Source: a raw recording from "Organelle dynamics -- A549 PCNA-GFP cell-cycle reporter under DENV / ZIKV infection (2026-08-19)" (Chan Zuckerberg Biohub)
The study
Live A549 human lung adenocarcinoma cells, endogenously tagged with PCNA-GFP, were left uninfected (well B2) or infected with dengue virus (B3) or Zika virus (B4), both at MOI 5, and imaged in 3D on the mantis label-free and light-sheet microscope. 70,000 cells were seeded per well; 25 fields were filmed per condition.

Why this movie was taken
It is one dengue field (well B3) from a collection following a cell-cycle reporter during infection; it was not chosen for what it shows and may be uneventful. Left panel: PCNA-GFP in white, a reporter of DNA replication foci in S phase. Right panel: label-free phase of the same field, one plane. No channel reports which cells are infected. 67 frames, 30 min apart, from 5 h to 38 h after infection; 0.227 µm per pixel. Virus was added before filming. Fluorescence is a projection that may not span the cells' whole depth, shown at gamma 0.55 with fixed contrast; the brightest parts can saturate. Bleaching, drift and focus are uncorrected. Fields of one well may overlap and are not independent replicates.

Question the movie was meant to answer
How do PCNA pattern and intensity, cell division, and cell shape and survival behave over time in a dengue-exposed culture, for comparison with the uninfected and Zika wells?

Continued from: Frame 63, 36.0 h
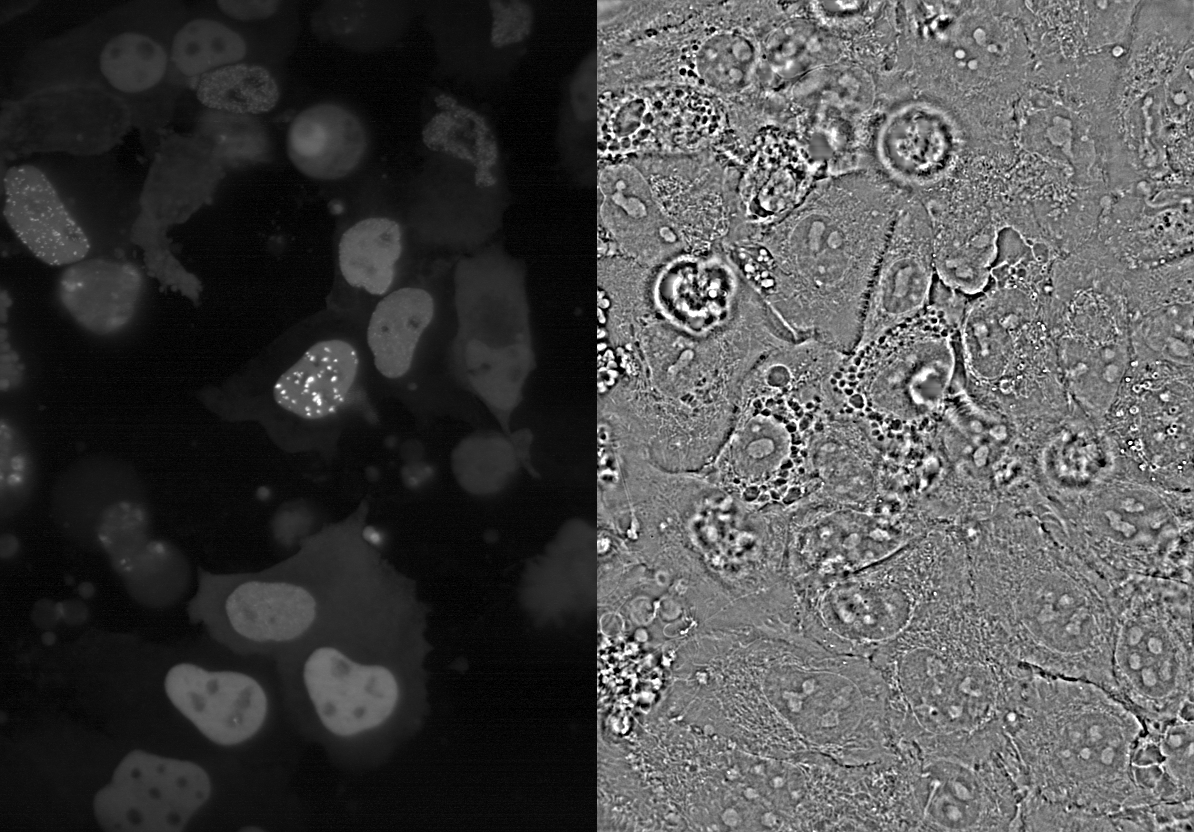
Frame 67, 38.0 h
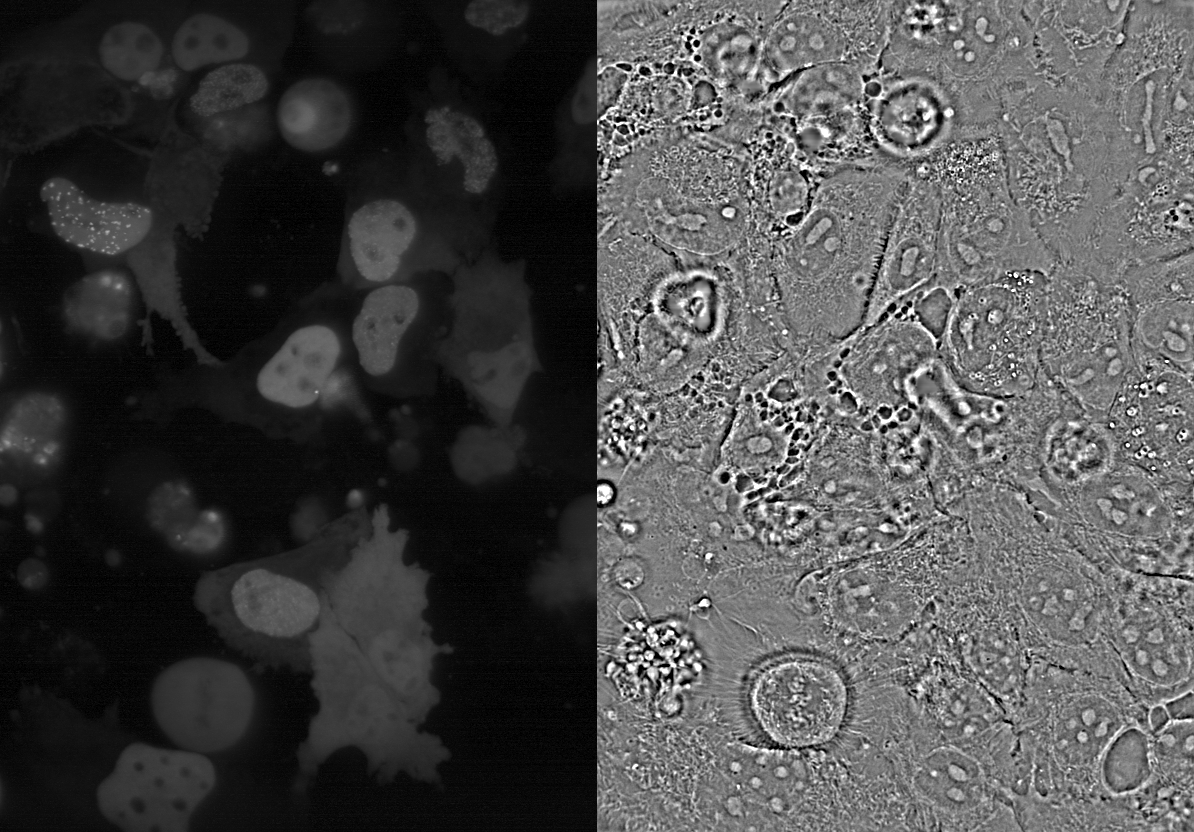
Both smooth nuclei of the lower pair were in G2, as their mitoses now show, so even after many deaths some cells in this field still go from S phase through cytokinesis. The right nucleus becomes deeply indented at 36.5 h. By 37.0 h its PCNA has spread through a rounded, furrowing cell, so envelope breakdown and chromosome separation took roughly 30 min or less. By 37.5 h its daughters have flattened, and faint nuclei are emerging at 38.0 h. Its neighbour is rounded on retraction fibres at 38.0 h, with a dark, PCNA-excluding metaphase plate. G2 lasted about 3 h and 2.5 h respectively. The neighbour was itself born at 12.0 h, so it has run a full 26 h cycle here: about 8 h of G1, 15 h of S and then G2.

The central nucleus drops from dense, bright foci to a few by 36.5 h and is nearly smooth by 37.0 h. It thus finished S despite the surrounding vesicles, but took about 22 h, far longer than its neighbours. The vesicles now look fewer and larger, perhaps through fusion.

The elongated nucleus bends but keeps its foci undivided. The smooth central pair also remains undivided, about 21 and 15 h after its foci faded, as does the smooth nucleus left from the earlier lower pair, 20 h after its own. Nothing here shows whether these cells are infected.

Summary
PCNA-GFP follows the replication clamp: foci mark active replication, smooth nuclei mark G1 or G2, and PCNA spreads through the cell when the nuclear envelope opens at mitosis. From 5 to 12 h the A549 cells cycled briskly. S-phase foci coarsened, thinned and vanished, and cells often divided one to a few hours later, including the lobed cell at 11.0 h. Several nuclei entered S phase together at about 14.5 h. Two right-hand nuclei completed S phases of 14.5 and 12 h at 20.5 h and divided at 23.5 h.

Death became convincing by 21 h, with blebbing, nuclear breakup and PCNA-bearing bodies. It took the dumbbell nucleus (22 h), the central binucleate-looking cell (24.5 h), the lobed cell's daughters (25.5–28 h) and a right-hand daughter (32 h). Large perinuclear vesicles spread from 32.5 h. Even so, one lower cell divided at 37 h, and its neighbour, born at 12 h, was in metaphase at 38 h after a 26 h cycle.

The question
Partly. PCNA patterns kept cycling and mitoses occurred throughout, while deaths and vesicle-laden cells accumulated after about 20 h. The 5.0 and 11.5 h frames show healthy cycling, 21.0 and 29.0 h show replication beside death, and 38.0 h shows metaphase beside vesicles and dead cells. There was no uniform cell-cycle arrest. Against three uninfected fields of the same experiment, rough phase texture, mainly dead granular cells plus some rounding, covered up to 12% of this field late on but never more than about 3% of theirs; a second dengue field reached 25% and one Zika field 9%. Blebbing after mitosis, slow return of nuclear PCNA and occasional death also occur uninfected, so these are not specific signs. Intensity trends are weak evidence because expression varies and bleaching, focus and saturation are uncontrolled. Infected cells are unmarked and fields of one well are not replicates, so attributing any single death or slow S phase to dengue is not possible.

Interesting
1. Replication timing split. Four nuclei lost their foci after only 3.5–8 h without the few, large foci of late S; one died and three had not divided 15–21 h later. The central nucleus instead took 22 h, and the elongated one nearly cleared at 33 h after 18 h, then regained foci by 34.5 h. Uninfected S phases mostly took 11.5–15.5 h (one at least 19.5 h), and all 23 uninfected exits measured ended in coarse, bright foci. Curtailed and stressed replication is likely; the cause is not known. Test with EdU pulses, DNA content, p21, γH2AX and RPA.

2. The lobed cell's daughters regained nuclear PCNA slowly and died 14–17 h after division, a right-hand daughter that never regained it died 8.5 h after, and the central cell, whose furrow probably regressed and which carried a probable micronucleus, died about 16 h after. Mitotic damage may predispose cells to delayed death; I am moderately unsure, as slow recovery is often survived in uninfected cells. Track lineages in all wells with a chromatin marker, an NLS import reporter and caspase dye.

3. The late perinuclear vesicles look dark where dense nucleoli look bright, suggesting watery vacuoles more than lipid droplets, though focus matters. A similar vesicle-laden cell appears in another dengue field as early as 14.5 h, and I saw none so filled in the three uninfected fields. ER-derived vacuoles are reported in Zika-infected cells [PMC9555206, PMC7508361]; here one vesicle-laden cell apparently still divided. Confidence is low. Stain for dengue NS3 or envelope, LAMP1, ER and lipid, and compare wells.

